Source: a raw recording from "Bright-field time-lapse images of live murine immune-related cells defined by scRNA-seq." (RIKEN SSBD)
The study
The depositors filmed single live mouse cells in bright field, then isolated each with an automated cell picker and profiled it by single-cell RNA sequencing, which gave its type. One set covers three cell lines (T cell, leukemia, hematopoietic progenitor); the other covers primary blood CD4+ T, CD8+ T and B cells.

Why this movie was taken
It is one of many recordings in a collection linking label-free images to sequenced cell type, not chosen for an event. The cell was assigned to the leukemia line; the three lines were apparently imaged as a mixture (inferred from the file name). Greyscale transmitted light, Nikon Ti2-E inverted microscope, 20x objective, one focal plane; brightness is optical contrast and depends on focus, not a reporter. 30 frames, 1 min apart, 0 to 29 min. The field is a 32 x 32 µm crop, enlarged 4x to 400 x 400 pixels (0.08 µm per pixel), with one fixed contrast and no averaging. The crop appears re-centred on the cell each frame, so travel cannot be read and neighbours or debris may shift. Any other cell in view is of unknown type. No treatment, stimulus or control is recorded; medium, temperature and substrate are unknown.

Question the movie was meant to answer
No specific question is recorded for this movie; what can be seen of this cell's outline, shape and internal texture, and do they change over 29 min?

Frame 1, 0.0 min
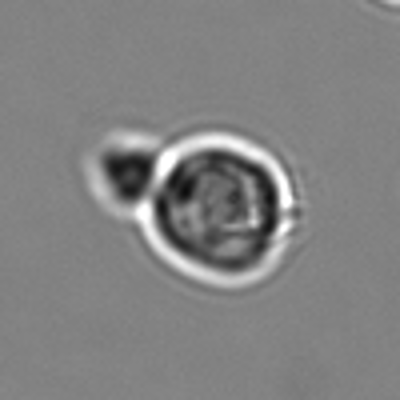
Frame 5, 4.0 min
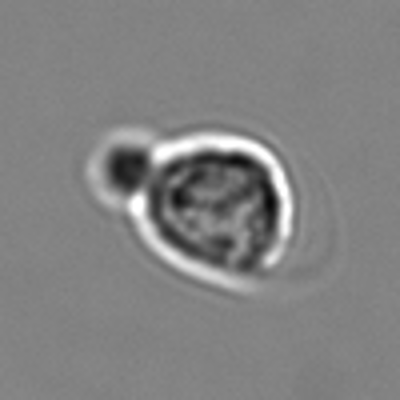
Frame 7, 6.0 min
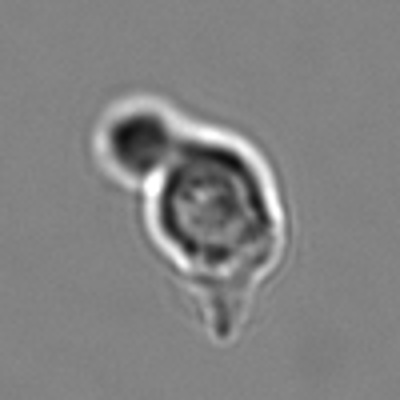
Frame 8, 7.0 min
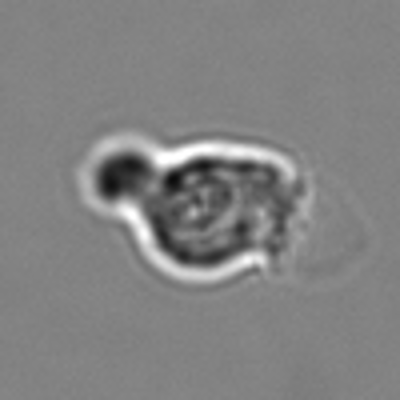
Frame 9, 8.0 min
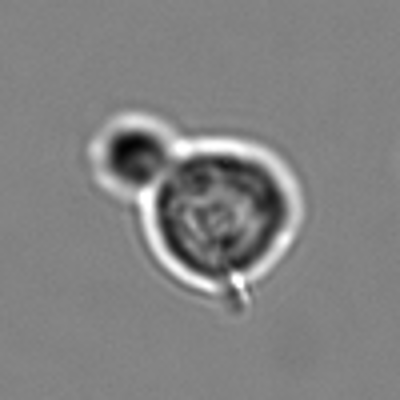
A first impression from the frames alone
The lobe's direction is mean-reverting, as if the cell's orientation were held. By eye the lobe stays within a sector of roughly 30° in almost every frame, despite repeated rounding and new fronts. It leaves clearly at 25 min, by about 40-45°, and returns over the next 3-4 min. For a free sphere about 10 µm across in a water-like medium, a Stokes-Einstein estimate gives thermal rotation of order 20° in a minute, which should accumulate to around 100° or more over half an hour. The observed swings do not accumulate. A tether or adhesion at the lobe or body, or active polarity locked to one direction, could provide the restoring effect. The notes assume weak attachment and do not address this.

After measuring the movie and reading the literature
The steady lobe is probably a trailing tail
In this one leukemia cell the dark lobe keeps pointing the same way because it sits at the rear of a cell that moves about 34 µm in the opposite direction, with the body swinging from side to side more than the lobe does; a real pull back to a set direction was not shown.

First, what failed. The claim that the lobe's direction is pulled back to a set value is not established: thirty frames cannot separate it from slow drift plus the noise of finding the centre of a changing cell. The tests that could decide it, with fixed cells, faster sampling or contact imaging, are not in this dataset.

The steadiness itself is real. The lobe averages 145° with a standard deviation of 13.5°; 27 of 30 frames lie within 20°, and the 44° excursion at 25 min has closed by 29 min. A freely suspended sphere would rarely stay so steady (p = 0.001), which rules out only an unattached, passive cell.

The crops hide travel, but the faint background can be registered. This cell moves about 34 µm, opposite its lobe. About half of that rests on two weakly registered steps; the good steps alone give 19 µm in nearly the same direction. The lobe is therefore at the rear, and in 15 of 16 extended frames the far edge lies opposite it. All three tailed leukemia cells held their tail opposite their net displacement; the tailless leukemia cell went nowhere, and a progenitor cell's lobe wandered all round.

In this cell the lobe also moved less from side to side than the body, 0.79 against 1.94 µm, and angle changes followed the body. The 25 min excursion is mainly the body shifting sideways. That suggests a gripping tail, but this part does not generalise: the other two leukemia tails slide 6.5 and 2.4 µm per minute, and only one is clearly steadier sideways than its body. Nor does the tail axis at one minute predict the next step in any of the three cells. With small body steps only, the swing difference is not significant (p = 0.10).

Could processing have made this? Re-centring shifts the crop but cannot rotate it, so it cannot hold an angle. It does hide travel, recovered here by registration; two centre definitions and two registrations agree. Noise in the body centre can exaggerate body swing. There is no averaging; fourfold enlargement adds no detail. One-minute sampling could hide movements between frames.

The best reading is a uropod, the rear tail of a polarised leukocyte, perhaps gripping at times. Adhesion and identity were not imaged. All three tails point to the same quadrant (p = 0.03, noticed afterwards), so flow or another shared cue remains possible. The record says nothing on this. Uropods on migrating leukemia cells are already in print (PMC7010256), as are rear-adhered leukocytes (PMC10651737). This is an ordinary new case.

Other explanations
1. Restoring torque on orientation, ~10%: cannot be separated from a slow walk plus noise; not needed for the excursion, which is mostly body swing.
2. Weak flow or convection dragging a cell with a sticky tail, ~15%. For: 3 of 3 leukemia tails lie at 108-145° (p = 0.03, noticed afterwards); the progenitor's net displacement (-34°) is similar though poorly registered. Against: T cell moves the other way (-20.5, +3.8 µm), tailless leukemia cell stays put; these may be stuck down, so this is weak. Flow was not recorded.
3. Cell stuck or wedged throughout, <3%: it moves 34 µm; well-registered steps alone give 19 µm.
4. Lobe is an attached small cell, bleb or debris carried at the rear, ~20% on identity: it is rounder and darker than the tapered tails of the sister cells. Appears continuous with the body in some frames. Compatible with the motion seen.
5. Crop or tracking artefact, ~3% for held direction: see full report.

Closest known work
Nearest opened: PMC7010256 (passages), human CLL cells. Same: leukemia cells polarise with a uropod at the rear, and polarised cells migrate faster and farther than round ones. Differs: human; no tail angle or tail stillness in the passages read.
PMC10651737 (passages opened), review of upstream migration. Same: uropod at the rear, a rear-adhered, front-detached mode, and a detached uropod steering as a 'wind vane'. Differs: T cells under imposed flow on defined ligands.
PMC3808352 (passages opened): neutrophil tail retraction limits advance. Differs: filamin-A mutant, chemoattractant.
PMC6527389 (passages opened): T cells under flow; cites the uropod as a possible direction setter.
PMC4928115 (not opened, search text only): rear tethers and microjumps of rolling neutrophils; differs, high shear.
Left as new: only the measured steadiness and body swing in a mouse leukemia line without a recorded stimulus, in one cell for the near-still lobe.

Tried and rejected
- Mean reversion (MSD, AR v random walk plus noise, shuffled increments): inconclusive at 30 frames.
- Lobe axis at one minute predicting the next body step: no, in 3 of 3 cells.
- Near-still tail in the sister cells: no, 0 of 2.
- Lobe fixed to the dish throughout: rejected, it advances about 34 µm.
- Swing test on small lobe steps only: biased, replaced by all steps.
- Progenitor displacement: registration unreliable, 20 of 29 pass and several sit at the search limit; not used as support.
- Automatic lobe detection failed in frame 25; read by hand. Tails in other movies read by eye from gridded sheets.

